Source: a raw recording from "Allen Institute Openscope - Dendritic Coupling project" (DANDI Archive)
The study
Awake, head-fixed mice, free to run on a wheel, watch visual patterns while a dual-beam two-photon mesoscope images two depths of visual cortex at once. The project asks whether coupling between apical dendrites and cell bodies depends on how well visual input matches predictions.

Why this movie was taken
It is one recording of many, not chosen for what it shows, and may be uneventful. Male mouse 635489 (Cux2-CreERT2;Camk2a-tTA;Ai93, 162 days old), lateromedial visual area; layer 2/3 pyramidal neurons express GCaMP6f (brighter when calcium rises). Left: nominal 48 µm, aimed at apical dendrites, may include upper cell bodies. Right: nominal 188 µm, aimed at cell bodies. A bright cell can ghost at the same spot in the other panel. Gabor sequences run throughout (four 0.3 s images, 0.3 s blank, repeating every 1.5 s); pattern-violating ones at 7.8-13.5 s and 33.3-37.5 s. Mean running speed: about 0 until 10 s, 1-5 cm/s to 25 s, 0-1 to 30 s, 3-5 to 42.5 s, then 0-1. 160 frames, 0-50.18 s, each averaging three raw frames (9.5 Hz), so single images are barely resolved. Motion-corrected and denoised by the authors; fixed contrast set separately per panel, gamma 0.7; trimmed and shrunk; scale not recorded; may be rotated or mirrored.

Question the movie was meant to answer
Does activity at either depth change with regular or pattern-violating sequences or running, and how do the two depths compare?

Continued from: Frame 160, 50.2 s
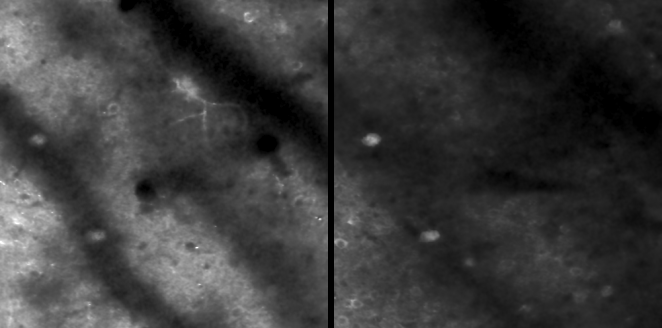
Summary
Layer 2/3 pyramidal neurons combine input near the soma with feedback onto apical tufts; GCaMP6f reports the calcium entering during spikes or dendritic depolarisation. Here, a few cells at each depth took staggered turns, while neuropil at both depths swung together by about a tenth. The deep, nucleus-filled lower neuron flared near 5.0, 25.2, 26.8, 33.1, 35.3 and 41.3 s, often lighting its dendrites, which cleared faster than its soma. Scattered deep neurons fired briefly, several together around 14.5 s, and some superficial cell bodies flared, as at 13.9, 30.3, 40.7 and 49.9 s.

A superficial branched dendrite fired weakly near 5.7 s, then sharply near 21.1, 32.5, 38.5, 43.9 and 48.3 s. Each sharp event rose within about 0.6 s; the largest, at 21.1, 43.9 and 48.3 s, filled a wide arbor and cleared from distal pieces first, suggesting bursts or regenerative dendritic events. Many superficial spots copied deep somata at about a fifth of their signal and were probably ghosts.

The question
Partly. Neither depth shows a clear response to violations or running: deep-cell onsets came at about 1.1 per second during violations and 1.3 otherwise, within chance, and neither they nor neuropil followed running speed. None of the dendrite's six events began in a violation period, but these filled only a fifth of the recording, so chance explains that easily. Regular sequences may leave a trace: neuropil at both depths ripples by about 1% at the 1.5 s sequence period. Another day's Gabor recording of this mouse shows such a ripple and its natural-movie recording no comparable peak, so it is probably sequence-driven, though crosstalk prevents assigning it to each depth. Comparing depths, the branched dendrite had no consistent deep partner, whereas a superficial vertical branch flared with most of the lower filled neuron's bursts. Unidentified parent cells, ghosts and only two violation periods prevent a test of coupling or small effects.

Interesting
1. The superficial vertical branch flared with the lower filled neuron at 25.2, 26.8, 35.3 and 41.3 s, but weakly near 5 s and barely at 33.1 s. Back-propagation may depend on spike rate or dendritic inhibition, as proposed for layer 5 tufts [PMC6974354]. Moderate confidence in the pairing here, low in the cause: the link is untraced, and recordings of this mouse on other days show mixed pairing. Trace the cell in a z-stack and compare soma and tuft calcium while manipulating inhibition.

2. The large lower-left cluster flared fully only at 4.7-5.4 s, rising with the upper filled neuron's single strong burst. It may be mainly that cell's tuft. Low confidence from one event, with several cells active together; tracing, or stimulating the upper cell alone, would test it.

3. The two filled neurons kept a nuclear signal, yet both still fired. Heavy GCaMP expression may buffer calcium and slow decay without silencing cells. Moderately confident they remain active, less so about the cause; measure expression, cell health and spikes by targeted patch recording.

